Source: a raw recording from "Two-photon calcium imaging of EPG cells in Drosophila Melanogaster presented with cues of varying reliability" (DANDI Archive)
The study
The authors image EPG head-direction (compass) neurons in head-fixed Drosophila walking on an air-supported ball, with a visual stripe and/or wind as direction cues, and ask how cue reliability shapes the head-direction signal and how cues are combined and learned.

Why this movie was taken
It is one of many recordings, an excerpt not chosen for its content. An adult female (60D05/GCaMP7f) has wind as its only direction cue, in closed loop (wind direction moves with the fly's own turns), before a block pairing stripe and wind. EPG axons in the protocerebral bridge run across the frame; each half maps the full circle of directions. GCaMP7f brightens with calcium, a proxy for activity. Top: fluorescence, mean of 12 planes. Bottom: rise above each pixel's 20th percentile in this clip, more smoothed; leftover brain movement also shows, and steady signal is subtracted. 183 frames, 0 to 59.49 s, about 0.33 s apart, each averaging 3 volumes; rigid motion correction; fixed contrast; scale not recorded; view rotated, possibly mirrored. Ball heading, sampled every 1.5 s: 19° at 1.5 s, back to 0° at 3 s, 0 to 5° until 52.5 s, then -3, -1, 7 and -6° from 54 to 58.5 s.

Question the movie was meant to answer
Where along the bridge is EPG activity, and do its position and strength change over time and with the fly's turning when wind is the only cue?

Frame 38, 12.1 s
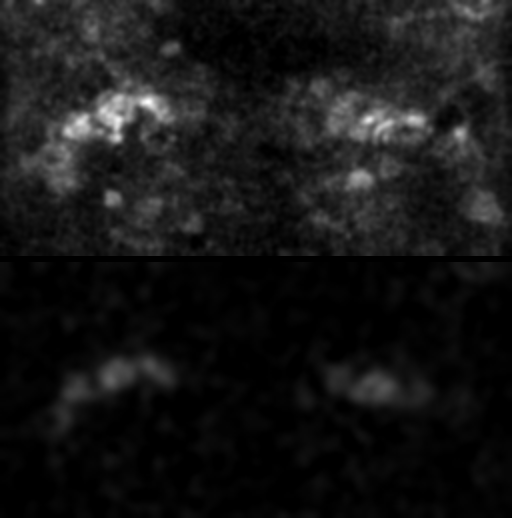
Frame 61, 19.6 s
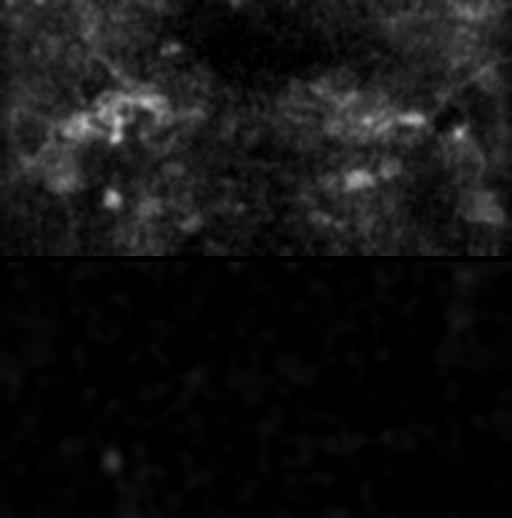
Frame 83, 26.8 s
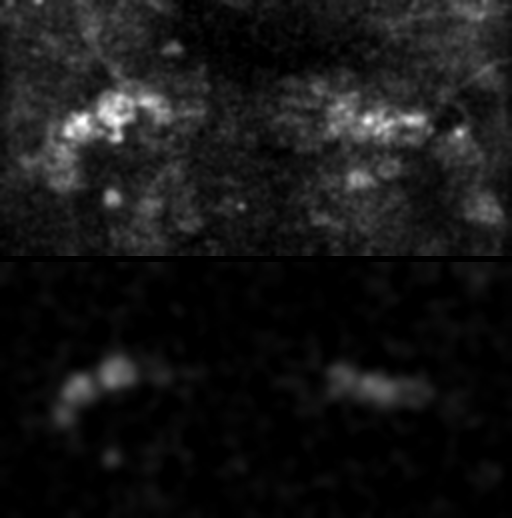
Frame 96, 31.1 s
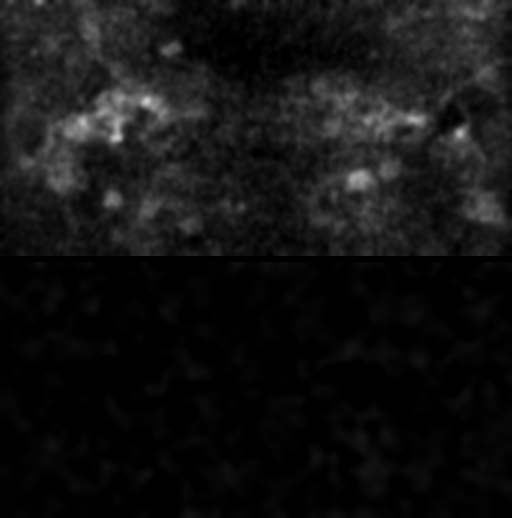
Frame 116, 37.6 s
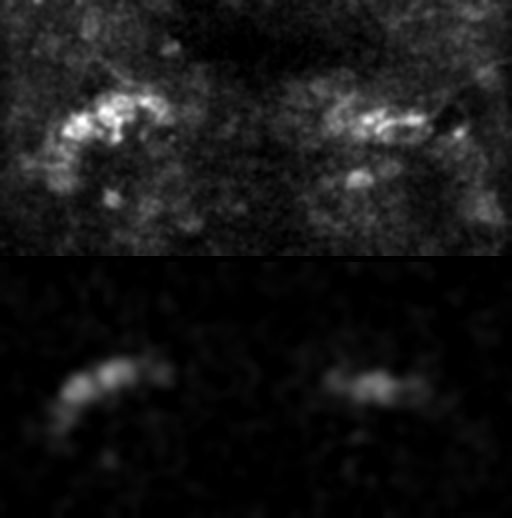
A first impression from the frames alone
Bump re-forms at nearly the same place after seconds at baseline. Seen: after near-dark periods, such as 6.9 s to about 12 s with only faint blinks and 49.4 to 50.7 s, activity returns to nearly the same glomeruli. Known: a ring attractor without a cue or a trace should be able to re-ignite at any angle or drift. Inference: a steady wind input, subthreshold or subtracted weak firing, short-term synaptic facilitation, or ring bias stores the position while calcium is low. The notes say that the bump sits elsewhere in another wind-only recording of this fly, so a fixed lock to these glomeruli is unlikely.

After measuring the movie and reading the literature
Fly compass signal fades, then returns in place
In a fly that hardly turned for 50 seconds, the compass signal repeatedly dimmed close to baseline and came back at nearly the same place, usually without vanishing completely, and this fading and returning has been described before.

What could not be tested comes first: wind was never switched off or rotated in a dip, and neither forward walking nor membrane potential is available. This movie therefore cannot tell a stored position from one refreshed by an unchanged cue.

What is seen. EPG neurons carry heading as a bump of activity. From 3 to 52.5 s the sampled heading is 0-5°, so the bump should stay put. It dims and brightens repeatedly, in both bridge halves together (r = 0.92) and not in background or somata. Of 14 dips, 12 on the left and 9 on the right end with the bump within 0.25 ROI step of where it was. The same measure moves with the 19° turn and at the end. After-dip error is about twice that of control windows without a dip (0.12 vs 0.05 left, 0.18 vs 0.09 right), partly because weak bumps are noisy.

The 'seconds at baseline' are mostly not baseline. The longest dip is 1.6 s at a 10% threshold and 2.9 s at 15%, and the cited 6.9-12 s has blinks inside it. Against a baseline from other dips, 13 of 14 keep a bump-shaped profile at 3-11% strength. The one that does not, 49.4-51.0 s, still returns in place and is the best case for a silent trace. Raw fluorescence is mixed: L1 stays above L0 and L3 in all 45 dip frames but not above L2, and R2 falls below R3 in 19. The dark look of the lower panel comes largely from percentile subtraction.

Other movies. Amplitude correlates with turning in four of four (0.32-0.75, weakest here). A return to the same profile after a still pause is distinctive in fly 34 (0.99, matched by 3% of window pairs) and in this fly's later recording (0.98, 5%), and not distinctive in fly 33 (0.95, 43%). In that later recording the dim bump moved about one ROI step and came back with little sampled turning: one episode, at odds with a frozen position.

Reading. Weak persistent activity with unchanged input is enough for most dips; this was among the first reader's options. The silent-trace and facilitation options are untested, and ring bias is disfavoured.

Prior work. PMC5306390 summarises Seelig and Jayaraman 2015 as seeing the bump fade in stationary flies and typically reappear in the same location, and suggests subthreshold storage. Low drift across stops (PMC11537979) and amplitude rising with rotation (PMC9729112; PMC5440168) are also published. What remains is the setting: bridge imaging with a wind cue. It is a known phenomenon.

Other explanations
(a) Silent trace (subthreshold voltage or facilitation). For: 1 of 14 dips has no residual bump. Against: 13 of 14 have one, and wind was constant. About 12%. One episode in another recording of the fly, where the dim bump moved and came back, speaks against a frozen position but not against a cue-refreshed one.
(b) Wind drive alone re-ignites the bump. Not separable here: wind was never changed in a dip. About 8% as sole cause. Return to the same place is reported for stationary flies.
(c) Fixed ring bias. Against: the bump shifts with the 19° turn and at the end, and occupies other glomeruli in this fly's other recording. Under 3%.
(d) Motion or laser flicker. Against: both halves follow, background and somata do not. Under 2%.

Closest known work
PMC5306390 (opened), nearest: a model paper that says of Seelig & Jayaraman 2015 that in a long-stationary fly 'the bump would sometimes fade, but it typically reappeared in the same location when the fly resumed moving', and proposes subthreshold storage. Same phenomenon and one of the same explanations. Different: ellipsoid body calcium there, bridge here; wind cue here; here returns also occur without sampled turning. The original was not in the collection (tried as PMC4704792), so I rely on the summary.
PMC11537979 (opened): in darkness, drift across stops over 300 ms is strongly peaked at zero. Does not treat near-baseline fading in the parts read.
PMC9729112 (opened): EPG bump amplitude is higher with higher rotational speed.
PMC5440168 (opened): bump amplitude varies with angular velocity in darkness.
PMC12321575 (opened): source; stable position when not moving.
PMC8425968 (opened): model with a stationary bump when the fly stops; nothing on fading.
PMC10881393 (opened): excludes standing still from phase analysis.
Left as new: only the setting (wind cue, bridge, residual profile in 13 of 14 dips).

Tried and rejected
Motion or laser flicker and fixed glomerular lock rejected. My first draft compared trough cosines against a baseline built from the same frames; replaced by a baseline from the other dips. It said L1 never drops below its neighbours: wrong for L2 (12 of 45 frames), and R2 drops below R3 in 19 of 45. It credited amplitude results partly to; they are from a check. It counted cosines in fly 34 that included strong path-end pixels; trimmed and redone with a within-movie reference. Comparison of trough F between two recordings of this fly (R2/R3 1.00 vs 0.66) dropped as evidence: focus and ROI match are unchecked. A check failed and was rerun as 26. Searches for wind-cue fading in EPG found no paper.

Processing: each frame averages 12 planes and 3 volumes (about 0.33 s) with smoothing, so shorter gaps are blurred over and a faint bump could partly be indicator decay or out-of-focus light. The 20th-percentile subtraction in the lower panel makes weak activity look black and explains much of the 'baseline' impression. The excerpt was picked as the most-turning of three random stretches, which does not create the returns.

